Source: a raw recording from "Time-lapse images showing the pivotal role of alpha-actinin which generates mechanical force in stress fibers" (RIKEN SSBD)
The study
The authors compare mouse C2C12 myoblasts expressing an shRNA against all four isoforms of the actin crosslinker alpha-actinin (a knockdown, not a knockout) with cells expressing a non-targeting shRNA. The dataset holds confocal time-lapses of stress fibers, FRAP of GFP-actin, and migration movies on glass or 2.3 kPa polyacrylamide gel.

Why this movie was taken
It is one of several control recordings for the single-cell migration assay. Live cells expressing non-targeting shRNA were seeded sparsely on fibronectin-coated glass and grown overnight. Grey is phase contrast (Nikon BioStation IM, 37 C, 5% CO2); there is no fluorescence, so no protein is marked. Single panel, 25 frames, 10 min apart, 0 to 240 min; 0.441 µm per pixel, field 353 x 265 µm. No stimulus or drug is recorded. Seven focal planes 2 µm apart were taken; the sharpest overall is shown throughout, so material at other heights may blur. Contrast is fixed, bright halos can clip, and drift and background are uncorrected. Stationary rings or shading are probably out-of-focus material or optics, and whole-field brightness changes probably instrumental (both inferred). The recording was not chosen for its content and may be uneventful.

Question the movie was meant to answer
How do control cells on glass move and change shape over four hours, as a reference for the knockdown cells?

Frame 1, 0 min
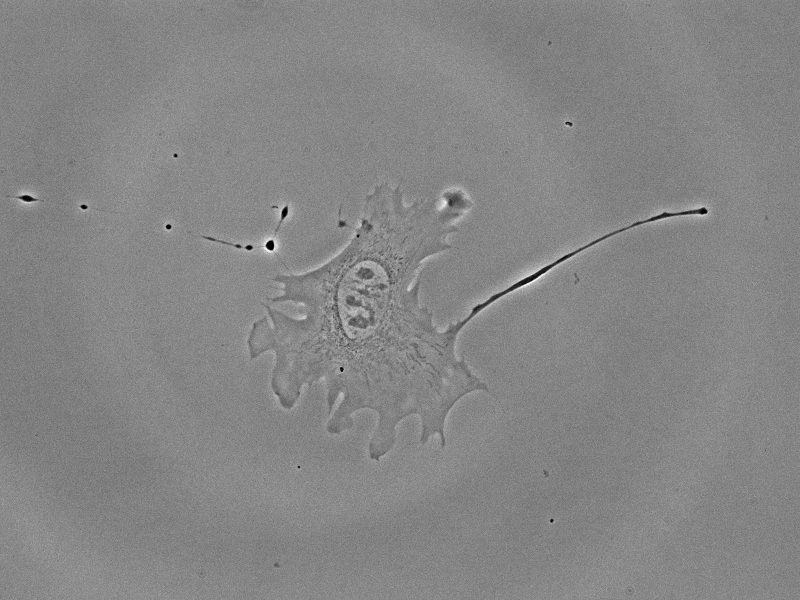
A C2C12 myoblast migrates by pushing its edge out with polymerising actin, gripping fibronectin through integrin adhesions, and pulling its body and rear along with myosin-driven stress fibers. Alpha-actinin crosslinks those fibers and helps tie actin to adhesions. This cell carries the non-targeting shRNA, so its alpha-actinin should be intact, and its movement on stiff glass is the baseline for the knockdown. Phase contrast marks none of these proteins, so their activity has to be inferred from cell shape.

The single cell is well spread and in interphase, with a smooth oval nucleus holding several dark nucleoli. Granules crowd around the nucleus, and thread-like bodies, probably mitochondria, radiate into the thin cytoplasm. Its margin alternates broad lobes with inward-curving arcs, as expected of a contractile edge pulled taut between adhesions. Lobes are most numerous on the side opposite the narrower upper arm, but one frame cannot show which are advancing.

A dense, slender process more than 100 µm long leaves one flank, probably a tail still anchored at its tip, although an extending protrusion is possible. Beaded strands beyond the opposite flank resemble membrane remnants left by earlier retraction, from this cell or another. The cell therefore looks multipolar, with no settled front yet evident.

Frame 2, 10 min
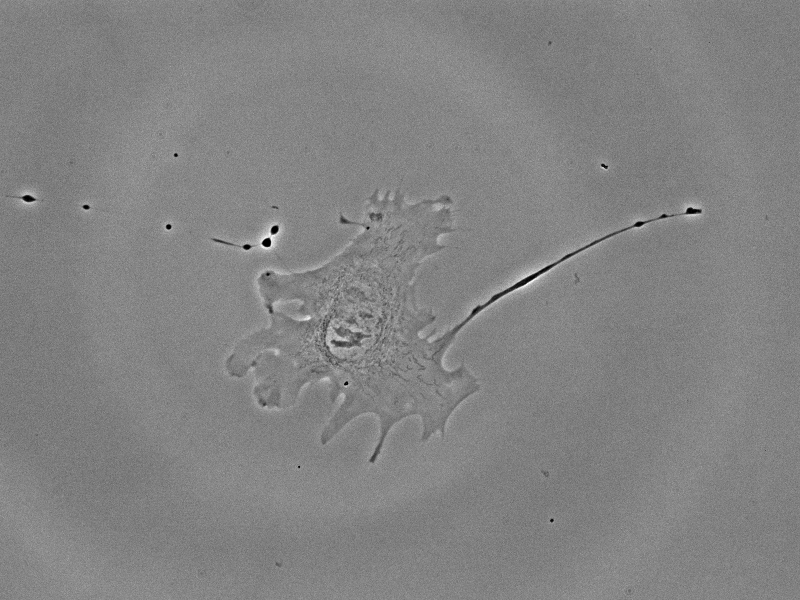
The myoblast is beginning to favour the flank opposite its long process. Lobes there have pushed out by roughly 10 µm and broadened into rounded sheets, probably through branched-actin polymerisation, and the nucleus has shifted about 8–9 µm toward that side and the lower lobes. Actomyosin or microtubule motors could be moving the nucleus. Granular cytoplasm now veils its upper half, either because organelles lie over it or because the focal plane differs.

Elsewhere the margin is being pulled in. One broad lower lobe has narrowed to a dense spike with its tip in the same place, so adhesion at the tip apparently held while the membrane beside it withdrew. The raised, bright-rimmed flap on the upper arm has settled into thin lamella, as a ruffle might.

The long process has kept its far end almost in place and become more beaded there, while its base has moved inward with the cell. That favours an anchored tail over a growing protrusion. A single interval cannot establish lasting polarity.

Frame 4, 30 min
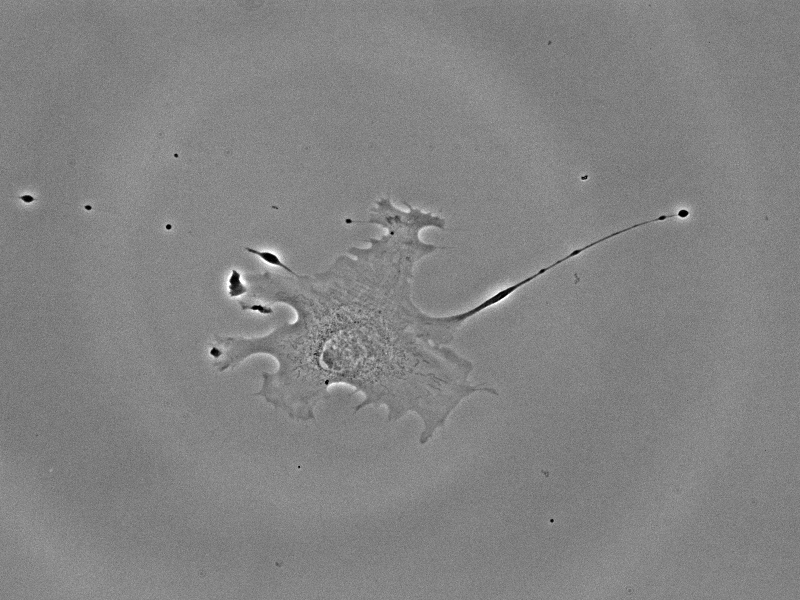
The myoblast keeps testing several directions while its nucleus begins to look different. The uppermost lobe on its outer flank fanned into a sheet with radial folds by 20 min, then folded into a dense, bright-rimmed clump by 30 min. Two similar clumps sit at neighbouring lobe tips: probably ruffles folding back where actin-driven extension outran adhesion, or an early loss of adhesion along this flank.

The lower spike whose tip had held was withdrawn by 20 min, so its adhesion probably released. The nucleus moved about 10 µm further toward the lower margin, while the upper arm narrowed between inward bites, suggesting a weakening pole. By 30 min the nuclear outline is clear on only one side, and of the several nucleoli seen before just one stands out in a granular interior. Early prophase would do this, but so would organelles lying over the nucleus or a different focal plane.

The long process has begun retracting: its tip rounded up and drew back roughly 8 µm, supporting a tail, and lamella filled the notch beneath its base. On the opposite flank, beads of the nearest strand merged and slid toward the cell, joined to its margin by a thread. That strand is therefore connected to this cell, as its own retraction fibre or a captured remnant.

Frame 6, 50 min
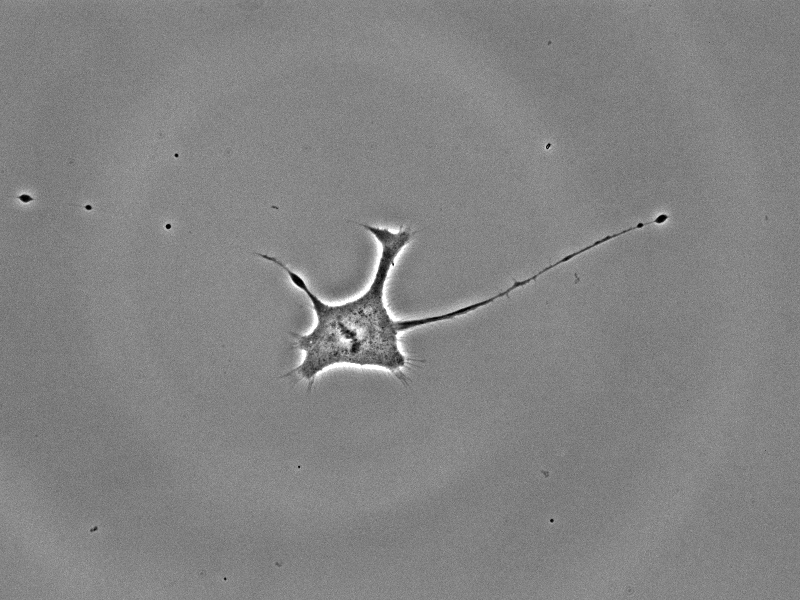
The myoblast has entered mitosis, so its rapid withdrawal over these 20 minutes is mitotic rounding rather than migration. By 40 min the smooth nuclear outline had gone and condensed chromosomes lay in an irregular central clump, as in prometaphase. By 50 min they form a dark, slightly kinked bar about 13 µm long, a nearly aligned metaphase plate seen edge-on, within an organelle-poor zone where the unseen spindle probably sits.

The lamella drew in on nearly all sides, shrinking the main body to about 45 µm across and making it thicker, hence its bright halo. In other cells, CDK1–cyclin B1 triggers kindlin loss and adhesion disassembly (PMC9106588), while Ect2-activated RhoA stiffens the cortex (PMC3763371). Fine retraction fibres at the corners still tether this cell; its upper arm is a stalk with a splayed foot, and its long tail persists. Rounding is therefore incomplete.

The cell's outlined area, processes included, had slipped only about 7% between 10 and 30 min, then halved by 50 min. The lobe collapse at 30 min was therefore at most the start of this withdrawal.

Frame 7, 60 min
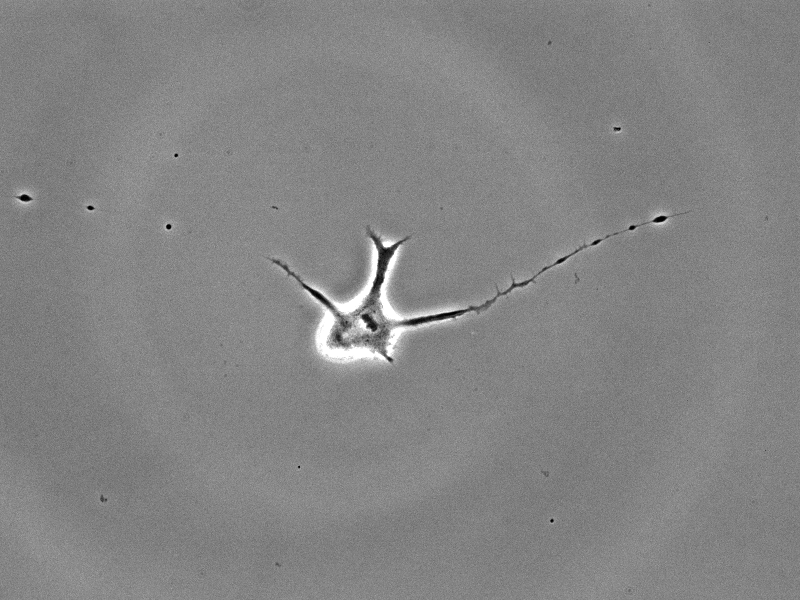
The myoblast is still in metaphase and is rounding up further while the plate tightens. The chromosomes now form one compact bar about 9 µm long, thicker and straighter than at 50 min, so the spindle has probably completed much of the alignment. No sister chromatids have separated, so anaphase has not visibly begun.

The lower flank gave way most. Its outer corner rounded up and lost its visible retraction fibres, leaving one short spike at the other corner, while a broader halo suggests a taller cell. Body and plate moved about 10 µm toward the bases of the three remaining processes, probably because cortical tension pulled against uneven anchorage.

Those processes still hold. The arm's foot narrowed into two prongs, and the opposite strand's swelling spread toward the body, confirming that it is a continuous cell process. The tail thickened near its base and became more beaded farther out, with its end bead nearly fixed. Cytoplasm is probably redistributing along a still-anchored tether.

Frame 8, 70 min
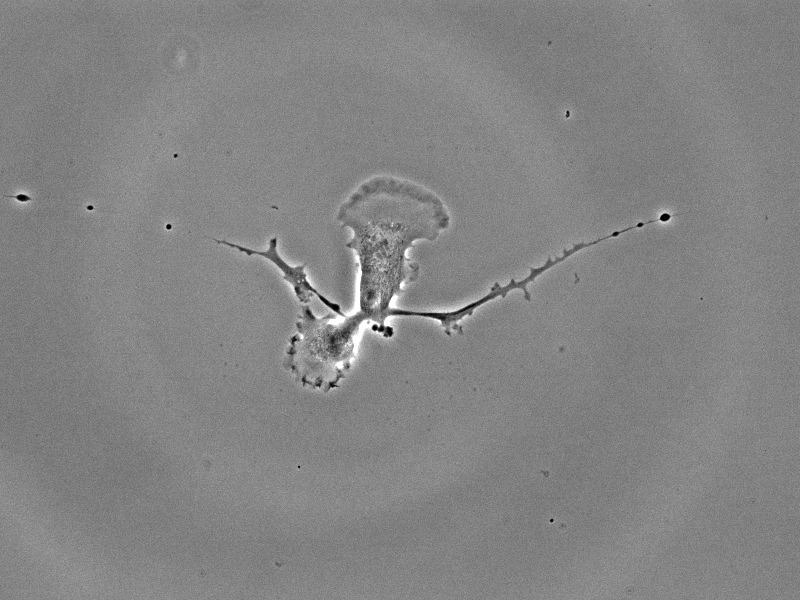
The myoblast has divided. Anaphase and cleavage happened between frames, and both daughters are already respreading, so exit from metaphase was fast. The plate is gone and two flat cell bodies lie roughly across its former axis, joined by a waist about 5 µm wide. This is probably the late furrow or intercellular bridge, and abscission cannot be judged here. Neither new nucleus is clear. The dark beads beside the waist may be blebs or remnants of the withdrawn lower spike.

One daughter has spread along the old upper arm into a smooth, organelle-free fan about 50 µm wide, reaching some 20 µm past the arm's former tips. The other spread over the opposite side behind small dark ruffles or spikes. Falling Cdk1 activity probably allowed adhesions and branched actin to rebuild.

The surviving processes widened and sprouted side spikes, and the strand near the second daughter lengthened by over 20 µm. Cytoplasm is probably refilling these tethers, which elsewhere guide daughter respreading.

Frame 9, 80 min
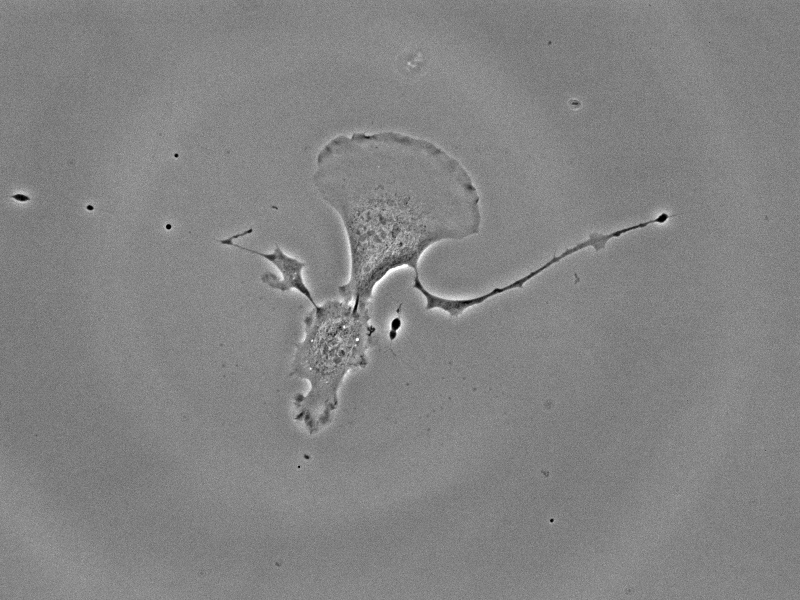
The two daughters are polarising away from each other, so respreading is turning into movement apart. The upper daughter's organelle-free lamella has widened from about 50 to 72 µm. Its front advanced roughly 20 µm in 10 minutes, probably by branched-actin polymerisation, while smooth concave sides and a tapering rear suggest contractile arcs behind it. The lower daughter replaced its rounded, ruffled sheet with a narrower lobe extending nearly as far the opposite way. Its dark perinuclear spots may be re-forming nucleoli, but neither nuclear outline is clear.

The waist has thinned to a dense rod about 8 µm long, probably the intercellular bridge or midbody, so abscission is not evident. Each daughter has apparently inherited one old process. The long tail now joins the upper daughter's flank by a thin neck and has bowed as that base moved, its tip still anchored. The broader opposite strand joins the lower daughter. The dark beads now lie detached from both cells, favouring shed remnants over blebs.

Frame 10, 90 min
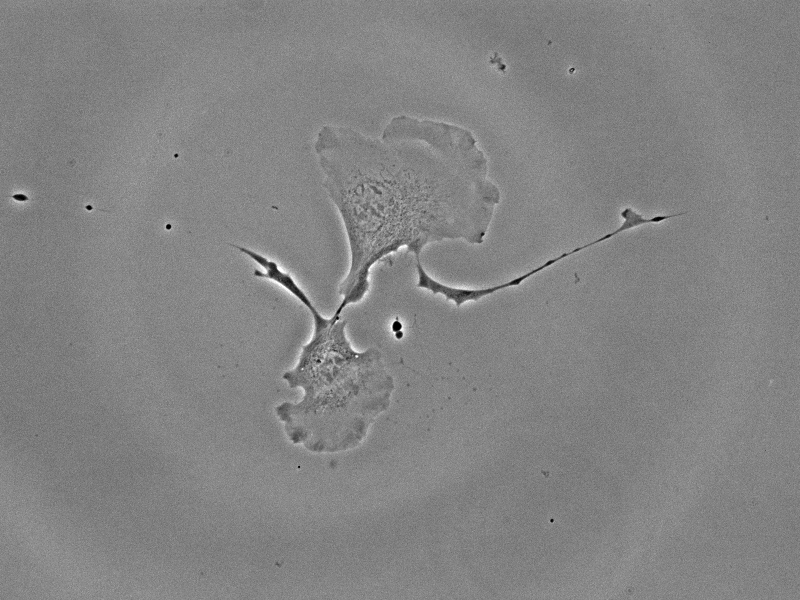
The two daughters are pulling apart by crawling in opposite directions, a traction-driven separation probably powered by their lamellae and resisted by the bridge. Their organelle-rich centers have moved roughly 20 µm farther apart. The lower daughter has now built a true front, its narrow ruffled lobe opening into a smooth fan about 50 µm wide, while its shoulders around the bridge drew into concave arcs.

The upper daughter's front slowed, gaining about 8 µm against 20 µm before, and split into two lobes. A ridge roughly along the former edge may be a contractile actin arc or a fold left as one lobe surged past. Thread-like organelles, probably mitochondria, now reach into its lamella.

The bridge has stretched into a thin strand of about 12 µm. A dark bead near its lower end could be the midbody, but abscission is not evident. The lower daughter's strand thickened and straightened as its spiky sheet withdrew, whereas the long tail remains anchored and sprouted a small lobe near its tip.

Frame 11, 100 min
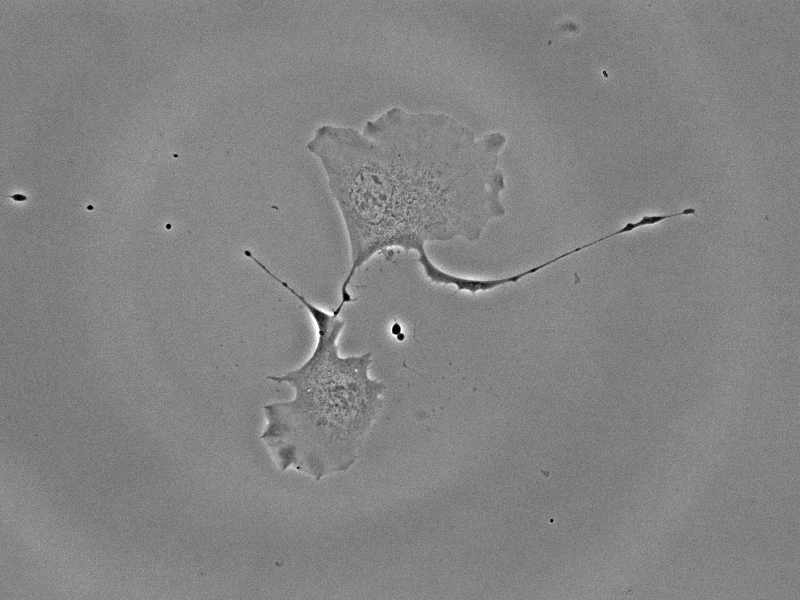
The daughters keep crawling apart, and each is now clearing its rear while staying tethered to its sister. Their organelle-rich centers separated by roughly another 10–15 µm, less than in the interval before. The lower daughter's front gained about 11 µm, but its fan narrowed as one flank drew into spikes and concave bites, so protrusion is being focused forward. The upper daughter's front slowed to about 3 µm and filled the cleft between its lobes. Dark nucleolus-like spots within a faint oval suggest that its nucleus is re-forming.

The upper daughter's rear swelling withdrew, leaving a strand of roughly 24 µm with a large bead and fine side fibers. That bead is probably cytoplasm stranded during retraction; the smaller one near the lower daughter remains the better midbody candidate. No break is evident.

The lower daughter's old strand lost its side branch, thinned to a beaded thread and drew its tip in about 9 µm, while its base became a dense wedge, so cytoplasm is probably draining back. The long tail still holds, its base thicker and its distal lobe reabsorbed.

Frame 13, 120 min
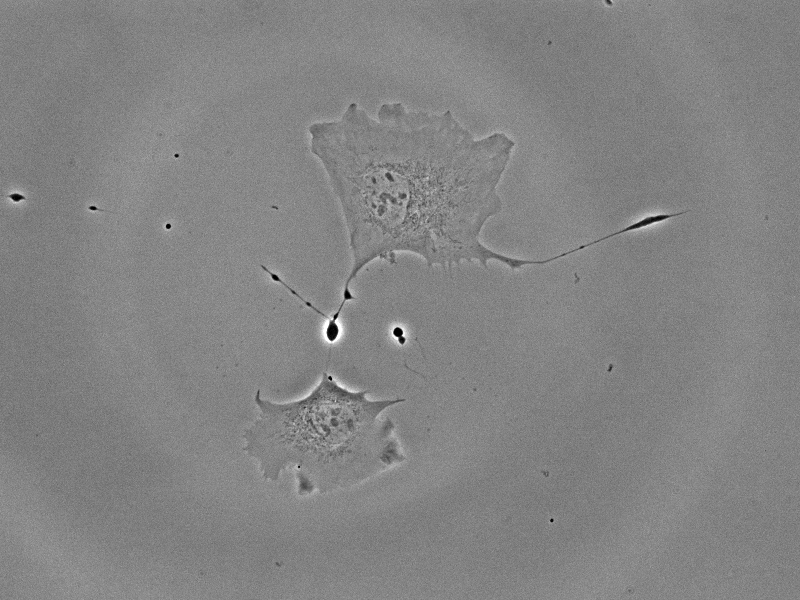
The lower daughter has released its rear, nearly freeing itself from its sister, while both return to interphase. Each now has a clear oval nucleus with several dark nucleoli, so nuclear envelopes and ribosome-making compartments have re-formed.

Most of the rear release came by 110 min: the broad neck collapsed and the margin jumped forward about 20 µm, probably as adhesions let go under actomyosin tension. The dense wedge did not drain back, as I suggested, but rounded into a 6 by 9 µm bead, stranded with its old process near the bridge. Only a faint thread now reaches the cell. It thinned beyond the midbody candidate, so this looks like tail stretching rather than visible abscission. The daughter widened to about 70 µm, and ruffling shifted between flanks, so its direction is unsettled.

The upper daughter's front barely advanced, but its rear flank spread over the long tail's base, leaving fine spikes. The tip stayed nearly fixed as distal beads merged.

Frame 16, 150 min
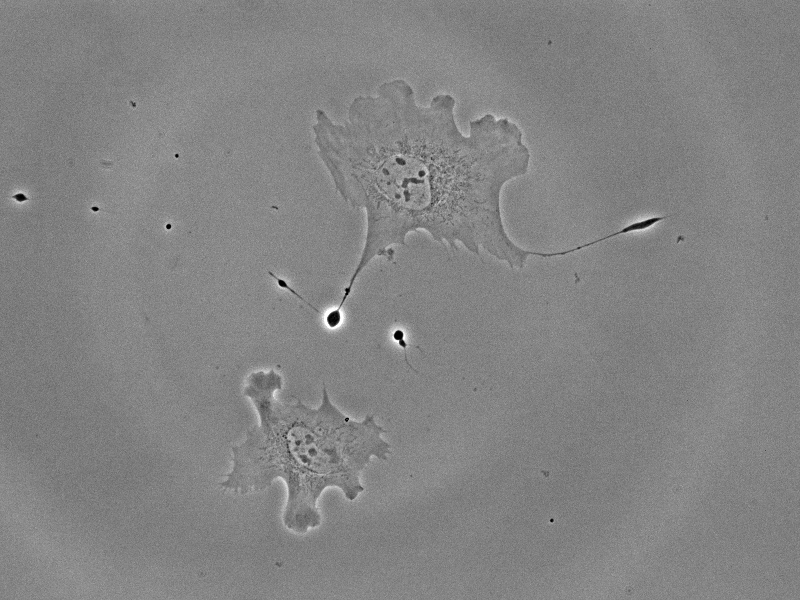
The daughters now look physically separate, and each is searching for direction on its own. The thread to the lower daughter is not visible from 130 min, only a spike pointing back along its path. The large stranded bead moved about 6 µm toward the upper daughter, as expected if opposing tension was lost. The thread gave way on the lower daughter's side of that bead, away from the midbody candidate, so this looks like rupture of a stretched tail rather than abscission. The candidate probably stays on the upper daughter's tether, having moved about 12 µm toward her. A separate dark granule riding along the lower daughter's margin has no clear origin and could be debris.

The lower daughter's nucleus moved about 15 µm, but its single front broke up. A side lobe surged and ruffled by 140 min, then collapsed to spikes as two others, one from a rear spike, opened into clubs. Rac-driven protrusions are probably competing without a winner.

The upper daughter resumed advancing, about 10 µm through separate lobes, with its nucleus following. It reabsorbed much of the bead nearest its body into a tapering rear, and its long tail's tip slipped about 10 µm, mostly in the last interval, so that anchorage is weakening.

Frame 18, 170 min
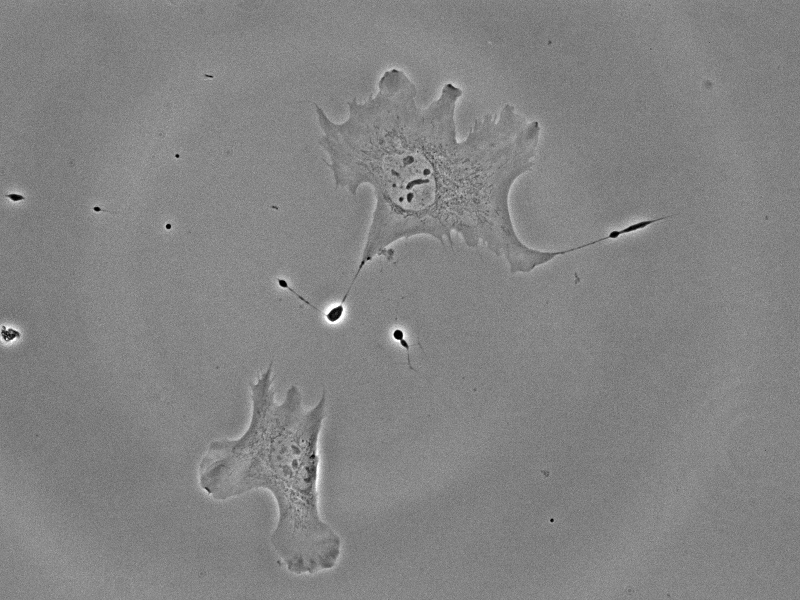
The lower daughter is narrowing its competition among protrusions and starting to leave the old bridge site. The upward club extended about 7 µm by 160 min, then collapsed to a spike. The lobe facing away from its sister advanced about 19 µm and widened from roughly 16 to 30 µm, while a neighbouring side lobe filled into a broad, ruffled sheet. Between 160 and 170 min the opposite flank drew in about 25 µm to a straight, bright-rimmed edge, probably by adhesion release and actomyosin contraction. The nucleus shifted about 10 µm away from it. The dark granule moved with that edge, which favours attachment to the cell over debris on the glass, though its nature stays unknown.

The upper daughter advanced only about 5 µm at separate lobes. Its tapering rear withdrew about 15 µm, exposing a thin tether to the large stranded bead, which remains unabsorbed. A pair of small dark beads, probably including the midbody candidate, travelled about 17 µm with this rear, so the candidate seems to be reeled toward the upper daughter. Its tail tip largely held, so the earlier slip has not become release; a bead now lying nearer the cell suggests cytoplasm is flowing inward.

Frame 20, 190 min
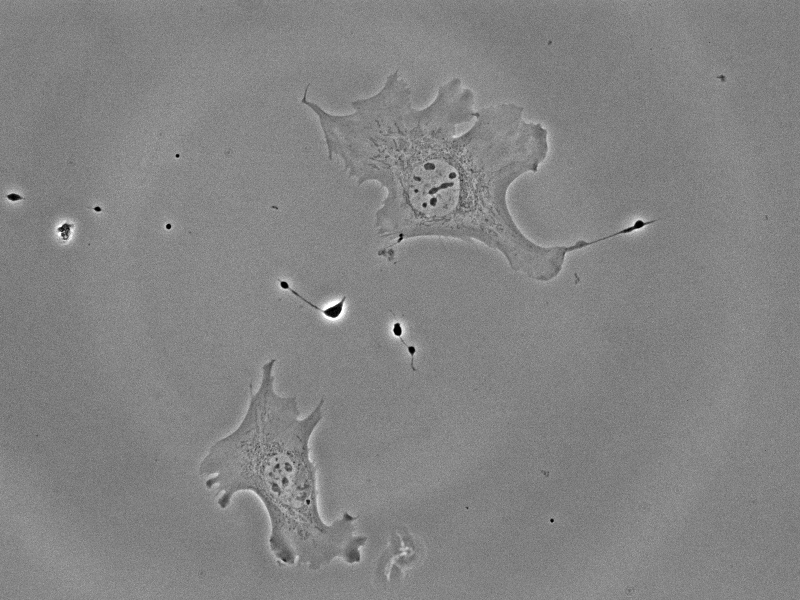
The upper daughter has broken free of the large stranded bead, leaving that cytoplasm and the old process behind as an apparently nucleus-free fragment. By 180 min their tether had gapped, and by 190 min only two dark beads at the cell's rear and a short spike on the fragment remained, as if contractile pull snapped it. Those two beads probably include the midbody candidate, and the break lies between them and the fragment. Delayed abscission of the old bridge is therefore possible, as is simple rupture. The upper nucleus shifted about 10 µm toward the tail side, where one lobe smoothed into a broad fan. The tail's tip drew in roughly 7 µm while lamella advanced over its base, shortening it from both ends.

The lower daughter did not settle on a front, so my reading that her competition was narrowing was premature. Both leading lobes broke into dark clubs, probably ruffles folding back where adhesion was weak, while the spikes facing her sister held. Her nucleus still shifted about 8 µm. The dark granule, if the same one, moved about 20 µm along her flank, far more than the nucleus, so it probably slides on or within her cortex.

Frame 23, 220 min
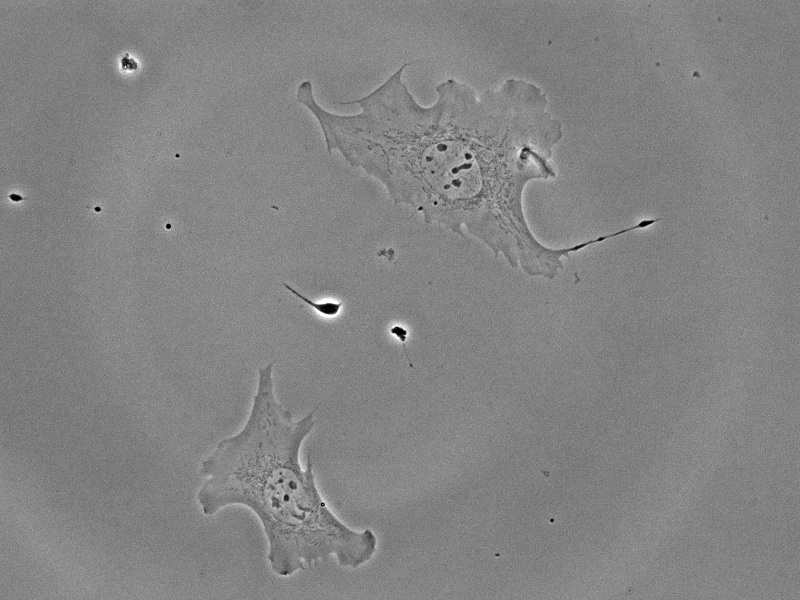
The daughters keep moving apart, their nuclei separating by about another 18 µm as rear contraction accompanies modest forward protrusion. The upper daughter's nucleus shifted about 11 µm away from her sister. Her rear corner, freed from the stranded fragment, drew in roughly 10 µm to a diagonal, spiky margin, probably as adhesions released, and the two beads that may include the midbody remnant stayed with that margin. Her flank lobe nearest the tail spread into a smooth fan, then a scalloped sheet. The tail tip held while its base briefly sprouted a lobe, then thinned. The fold-like object on that flank could be captured floating debris rather than a ruffle.

The lower daughter reopened her collapsed clubs into lobes and advanced about 5 µm there, so those collapses were only pauses. Her nucleus moved about 8 µm the same way while the opposite spikes held. The dark granule remains at her edge.

The stranded fragment's side bead moved inward, back outward, then apparently merged with the main bead. Changing cortical tension could drive this without a visible nucleus.

